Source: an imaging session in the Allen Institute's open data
# Seven familiar pictures hold most interneurons down, and an eighth does not

In this mouse's primary visual cortex, most inhibitory neurons were more active in front of a blank screen than during a stream of familiar photographs. Each flash gave many of them a brief push, but the lasting effect of the stream was to hold them down. One photograph out of eight was the exception. While it repeated, nearly four in five interneurons rose, on average to roughly their blank-screen level, and one in ten moved the opposite way.

A different photograph produced a second surprise. The mouse never reported its arrival, although the interneurons registered it clearly.

## The circuit and the experiment

Cortical interneurons inhibit excitatory cells and also one another. Other work has established the main roles. Parvalbumin (PV) cells inhibit cell bodies and track local excitation. Somatostatin (SST) cells inhibit dendrites and other interneurons. Cells containing vasoactive intestinal peptide (VIP) mainly inhibit SST cells, which inhibit them in return. Neurogliaform cells, common in layer 1, supply slow inhibition. Strong input to one class can therefore lower activity in the rest.

Here all these classes were targeted together with the calcium indicator jGCaMP8s, so no cell's class is known. The account rests on 470 cell bodies in a column 400 µm wide, imaged 9.5 times a second at eight depths from 44 to 314 µm. That spans roughly layer 1 to the bottom of layer 2/3. Activity is given as percent change in fluorescence from each cell's baseline (ΔF/F), and differences are given in percentage points. The baseline is not silence, so doubled ΔF/F does not mean doubled firing.

The mouse, a four-month-old female, was at the last stage of training on a change-detection task. A photograph flashed for 250 ms every 750 ms, typically 12 times, and then another took its place. Licking at the change earned water. No flashes were omitted. Five minutes of blank grey screen came before and after the hour-long task, and a repeated film clip ended the session. Pictures are named here by their catalogue numbers; their content was not available, nor was pupil size.

After five warm-up changes that brought free water, the mouse worked for 25 minutes, reporting 93 of 128 changes and licking at only 2 of 19 sham changes. Then it quit, and reported just 4 of the remaining 187. It ran for most of both periods.

The basic responses were conventional. A repeated flash briefly raised activity in 70% of cells and lowered it in 11%, and 11% gave an extra kick when the picture vanished. Some of this brief response may come from the glow of surrounding processes: subtracting that glow in full halved its size and left just under half of the cells excited. In 30% of cells, activity climbed through the grey gap toward the next flash, as VIP cells are known to do with familiar pictures (Garrett et al., 2020, eLife). While the mouse worked, a changed picture evoked a larger average response than a repeat, 7.1 points against 4.0.

## 1. One picture lifts most of the population

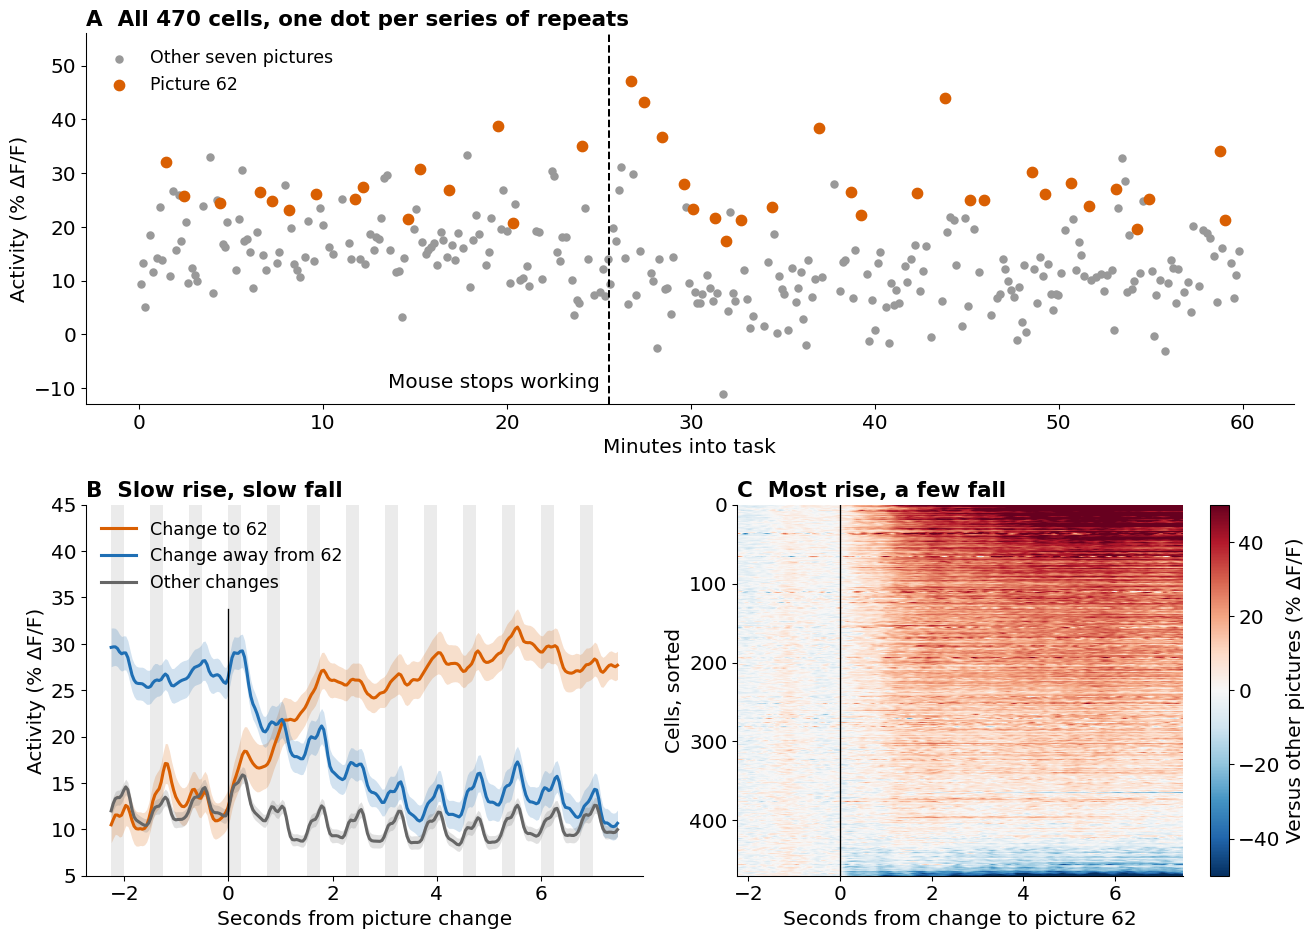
*A: mean activity over the fifth to ninth flashes of each series. B and C: fluorescence around changes after the mouse had quit, when drinking rarely interfered. Grey stripes mark flashes; shaded bands are standard errors.*

Once picture 62 had repeated a few times, the population sat at 28% ΔF/F, against 13% for the other seven pictures. All 40 series of picture 62 exceeded the median of the series around them. With running, licking and time in the session allowed for, 368 cells (78%) were reliably raised and 46 (10%) were reliably lowered. These two groups are called the majority and the minority below.

The majority's fluorescence rose slowly, taking 1.1 s to get halfway and about 3.5 s to get 90% of the way. After the picture was replaced it fell halfway in about 1.8 s, and a quarter of the excess remained at 3 s. The population's excess was as large in the grey gaps (15 points) as during the flashes (14 points).

The cells' firing may have switched much faster. Their individual fluctuations on the blank screen died away with a time constant of about 1.3 s, and a calcium signal that sluggish would turn a sudden step into much this climb. Firing inferred from the fluorescence rose within the first flash and gap of picture 62, and fell back within the first flash and gap of its successor.

The size of the flash responses gave little hint of the lift. The first flash of picture 62 evoked 6.6 points, within the range of the other pictures (1.9 to 7.2). Its later flashes evoked the second smallest response of the eight. Picture 62 thus sets the level on which flash responses ride, and that level differs between pictures far more than the flash responses do.

Running does not explain it. The mouse averaged 36 cm/s during picture 62 and 34 cm/s otherwise, and the difference in activity survived in the few moments when it stood still (20% against 2%). The rise appeared both before and after the mouse quit. It also belongs to the cell bodies: 338 cells still showed it when the glow of the surrounding processes was subtracted in full.

## 2. The rise looks like a release from suppression

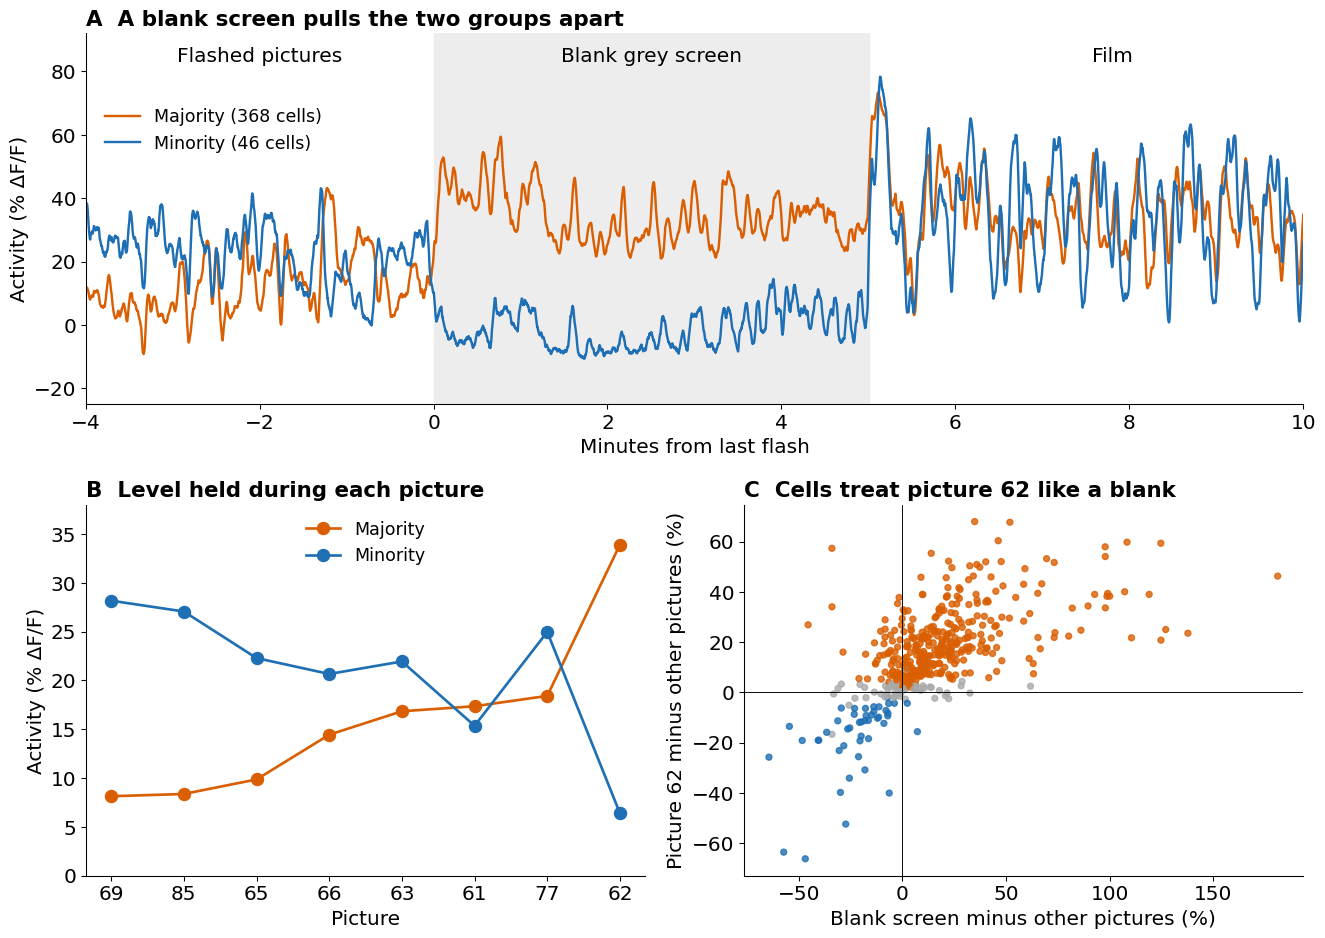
*The groups are defined by their response to picture 62, so the blank screen in A and C is a separate test of them.*

When the task ended and the screen stayed grey, the two groups parted within seconds and remained apart for five minutes. Compared with the seven ordinary pictures, 316 of the 368 majority cells were higher on the blank and 44 of the 46 minority cells were lower. The blank before the task gave the same pattern more weakly, with 265 higher and 44 lower, so slow drift is not the cause. The rise was reliable in about 70% of the majority after the task and 55% before it. Across all cells, the effect of the blank predicted the effect of picture 62 with a rank correlation of about 0.65.

The levels matched too. During running after the mouse had quit, the majority sat at 13% under the ordinary pictures, 35% under picture 62 and 37% under the blank. The simplest reading is that seven pictures suppress these cells and picture 62 fails to. Picture 62 was not simply a blank, however: running added about 8 points to the population under it, against about 1 on the blank.

The minority are candidates for the source of that suppression. Their typical flash response was 2.5 times that of the majority. Picture 62 was their weakest stimulus, evoking 4 points against 7 to 10 for the others. Their shortfall was already evident during its first flash, but the majority began to rise during that same flash, so timing does not settle which group leads. The two pictures that held the minority highest, 69 and 85, also held the majority lowest.

Other work offers a mechanism. SST cells favour high contrast, whereas VIP cells favour low contrast and are suppressed by high (Millman et al., 2020, eLife). My guess is that the minority is rich in SST cells and that picture 62 offers little contrast to this patch of cortex. The majority is too large to be VIP cells alone. SST cells could reach the other classes directly, or by quieting the excitatory cells that drive them.

Three observations count against a simple seesaw. Among the seven ordinary pictures, the opposition between the groups was only a trend (correlation −0.62, p = 0.14). With picture and running accounted for, the groups fluctuated almost independently (about +0.1). And the film held both high at once, at about 35%. An active minority therefore does not always bring a quiet majority. A slow effect of picture brightness on the pupil also remains possible.

## 3. The previous picture lingers in the calcium signal

All eight pictures left a pattern of fluorescence that outlasted the flash. In the last 200 ms of the grey gap, the population still identified the repeating picture 99% of the time, on series not used to learn the patterns. Chance is one in eight.

The pattern also survived the picture's replacement. The population identified the previous picture 97% of the time during the first flash and gap of the new one. It still did so 60% of the time after 3 s, and 36% of the time after about 7 s, against a chance level of 14%. The same test could not identify the picture yet to come (10 to 12%).

The trace was a fading copy of the old pattern, with 96% of cells still leaning toward their old level at the second flash. Half of the old pattern remained then, and 18% remained at the fifth.

Slow clearance of calcium would produce just such a copy, and probably accounts for much of it. At the second flash, the third of cells with the slowest signals kept 63% of the old pattern, and the quickest third kept 42%. Inferred firing identified the current picture about 90% of the time, but the previous one only about 40% of the time during the first flash and gap, about 20% after 3 s, and at chance after 7 s. That inference can also strip out firing that truly fades slowly. Even so, the lingering glow is not evidence that these cells hold the memory that change detection needs.

## 4. Interneurons register a change that the mouse never reports

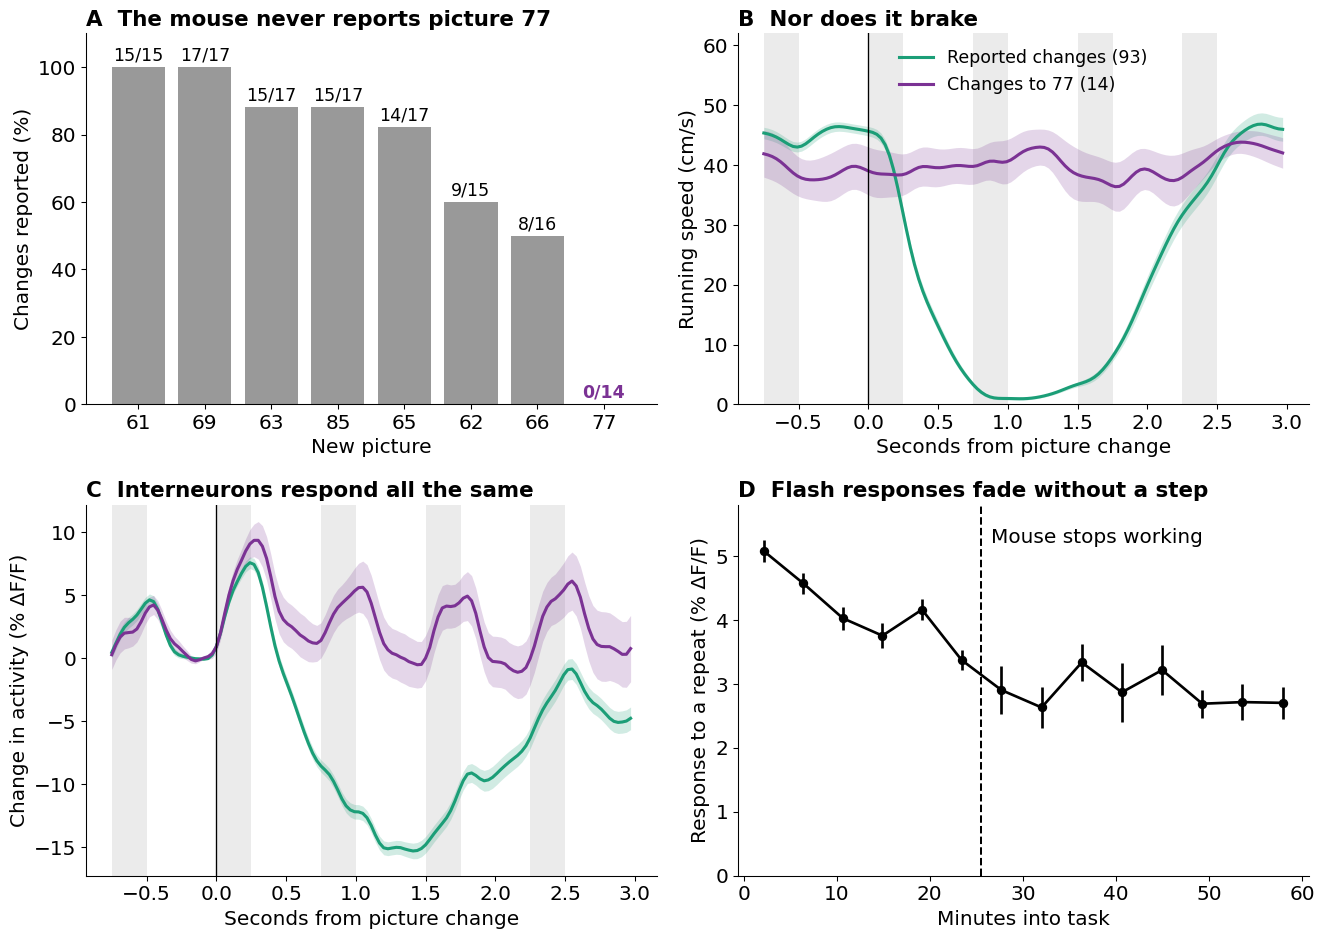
*A to C: the period when the mouse was working. D: responses to repeats across the hour, during running at 30 to 60 cm/s.*

While working for its water, the mouse reported 93 of 114 changes to seven of the pictures, and none of 14 changes to picture 77. Those 14 were spread through the working period and followed all seven other pictures. The mouse did not lick late, and it did not hesitate. On reported changes it braked from 46 to about 10 cm/s by the time of its first lick, half a second in. For picture 77 it ran straight on.

The interneurons had no such blind spot. A change to picture 77 evoked 7.8 points, compared with 5.7 for its repeats and 6.8 for the changes that the mouse reported. Within about a quarter of a second, their joint activity separated a change to picture 77 from a repeat of it with a score of 0.89, where 0.5 is chance and 1 is perfect. Reported changes scored 0.93. Conversely, picture 69 evoked the weakest population response at a change, and was reported 17 times out of 17.

The change pattern tended to be somewhat weaker on misses as a whole than on hits, but it was not reliably weaker for picture 77. So small a difference sits poorly with a complete failure to respond. The failure may lie in how later circuits turn visual activity into action, although the excitatory cells that carry the signal onward were not recorded. One guess is that the mouse had learned to respond to certain features appearing, and that picture 77 lacks them. It did report 10 of 14 changes away from that picture.

## 5. The mouse quits abruptly, but flash responses fade gradually

The mouse reported 12 changes in a row and then all but stopped, having received about 0.7 ml of water. Flash responses during steady running showed no matching step (panel D above). At equal speed before and during the flash, the response to a repeat averaged 4.2 points before quitting and 2.8 afterwards. Most of the decline took place while the mouse was still performing well, and it levelled off soon after the mouse stopped. The drop looks more abrupt if moments of braking are included, because the mouse slowed more often after quitting and slowing itself lowers activity.

The population went on signalling changes that the mouse now ignored, with the speed-matched score slipping from 0.92 to 0.84. Picture 62 also kept its effect, holding the population about 10 points above the ordinary pictures during running before the mouse quit and about 15 points afterwards.

A plausible account is that thirst or arousal waned smoothly, lowering visual responses, until behaviour crossed a threshold. Habituation and slow optical changes could also produce the fade, since overall fluorescence dimmed by about a tenth over the hour, and one session cannot separate them. A few cells did appear to switch off around the time of quitting. They lay at the edge of the field, were most likely drifting out of view, and are excluded throughout.

## 6. Stopping lowers nearly all interneurons, most of all when the mouse drinks

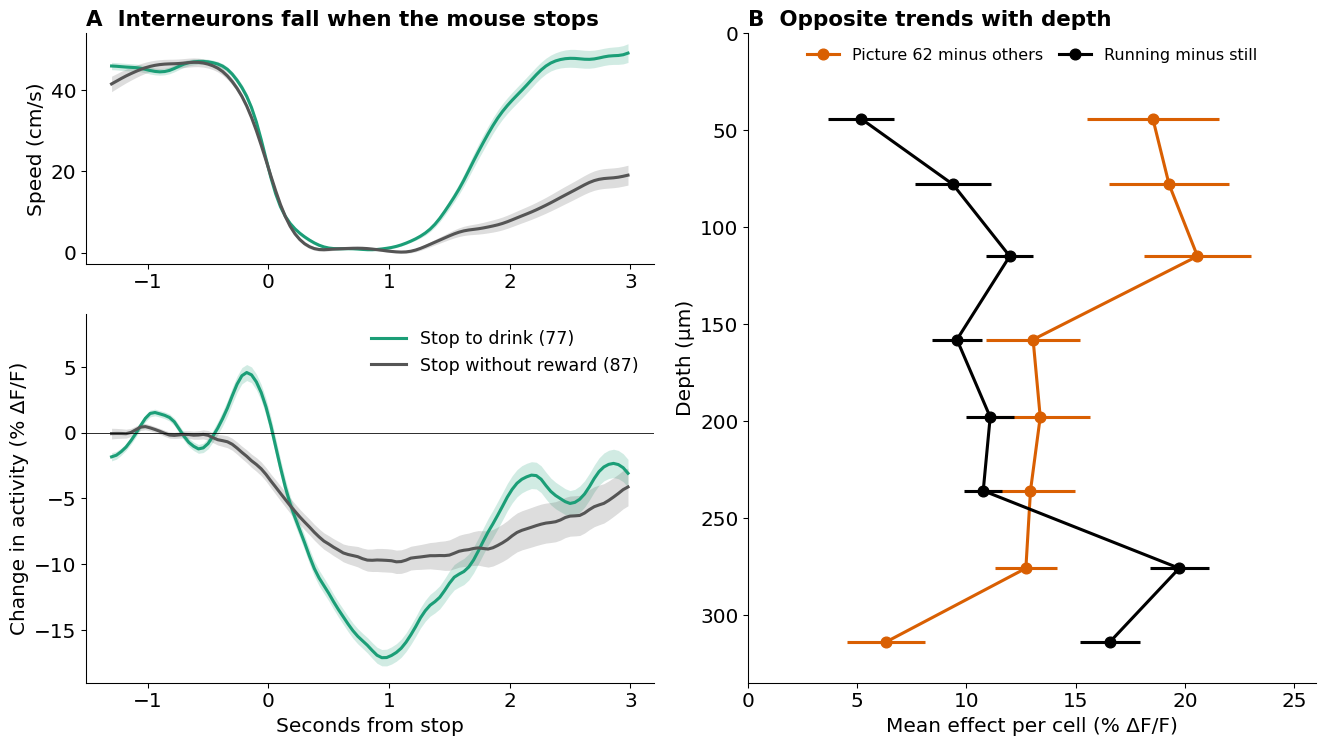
*A: stops aligned on the moment speed fell through 20 cm/s; brackets give the number of stops. The early green peak is the response to the changed picture. B: means and standard errors across cells.*

During the pictures, locomotion moved nearly all cells the same way, whichever group they belonged to. When the mouse set off, 449 of 470 rose and 2 fell. When it stopped to drink, 438 fell and 1 rose, and the population lost 16 points within about a second. That is twice the size of the response to the change itself. About four in five cells still fell with the surrounding glow subtracted in full. Missed changes, through which the mouse kept running, brought no such dip.

This contrasts with a report that reward activates most VIP cells across the cortex during early learning of an auditory task (Szadai et al., 2022, eLife). Here, in the first 0.75 s after water arrived, only 10 cells exceeded their level before the change. About 50 did so later, but by then the mouse was running again. In this trained mouse, which halted to drink, any reward signal was apparently outweighed by the halt.

Stopping accounts for much of the fall. Unrewarded stops with almost identical braking lowered 408 cells, by a population average of 9.5 points. The remainder could reflect drinking, the change of picture or engagement, since these unrewarded stops came after the mouse had quit.

The likely mechanism is withdrawal of the excitatory and neuromodulatory drive that accompanies running. During visual stimulation, running is known to raise VIP, SST and PV cells alike (Pakan et al., 2016, eLife). Here the effect depended on the stimulus: running added 12 points during the pictures but about 1 point on the blank screen, although the blank included only 43 s of stillness. That dependence argues against brain movement as the main cause.

## 7. Picture 62 matters more near the surface, and running more at depth

The two large influences reached every depth but ran in opposite directions through the column (panel B above). Picture 62 added 20 points to cells at 44 to 115 µm and 9 points to cells at 276 to 314 µm. Running added 9 points to the upper cells and 18 to the deep ones. A simple loss of signal with depth could not produce both trends. A cell's sensitivity to one influence said little about its sensitivity to the other (rank correlation 0.11).

Deep cells were also more often driven by individual flashes, 83% against 62%. The minority occurred at every depth, without sideways clustering, but made up 20% of the deepest plane and 8% of the rest.

These gradients probably reflect a changing mix of classes. VIP and neurogliaform cells are known to be concentrated near the surface, while PV and SST cells become more common below. Deep cells may follow feedforward excitation, which running amplifies, while upper cells may chiefly reflect how much inhibition the current picture recruits.

## What carries beyond this mouse

These are observations from one column on one day, and the special roles of pictures 62 and 77 may be peculiar to this patch of visual field and this animal's training. No new pictures were shown, so the suppression need not depend on familiarity. The broader lesson is that an interneuron's brief response to a flash and its sustained response to the same picture can have opposite signs. Between a quarter and a half of these cells, depending on how much surrounding glow is subtracted, were excited flash by flash yet held below their blank-screen level. The proposed circuit makes a testable prediction: if the cells' molecular identities are established, the small group that falls under both picture 62 and the blank should be rich in SST cells.

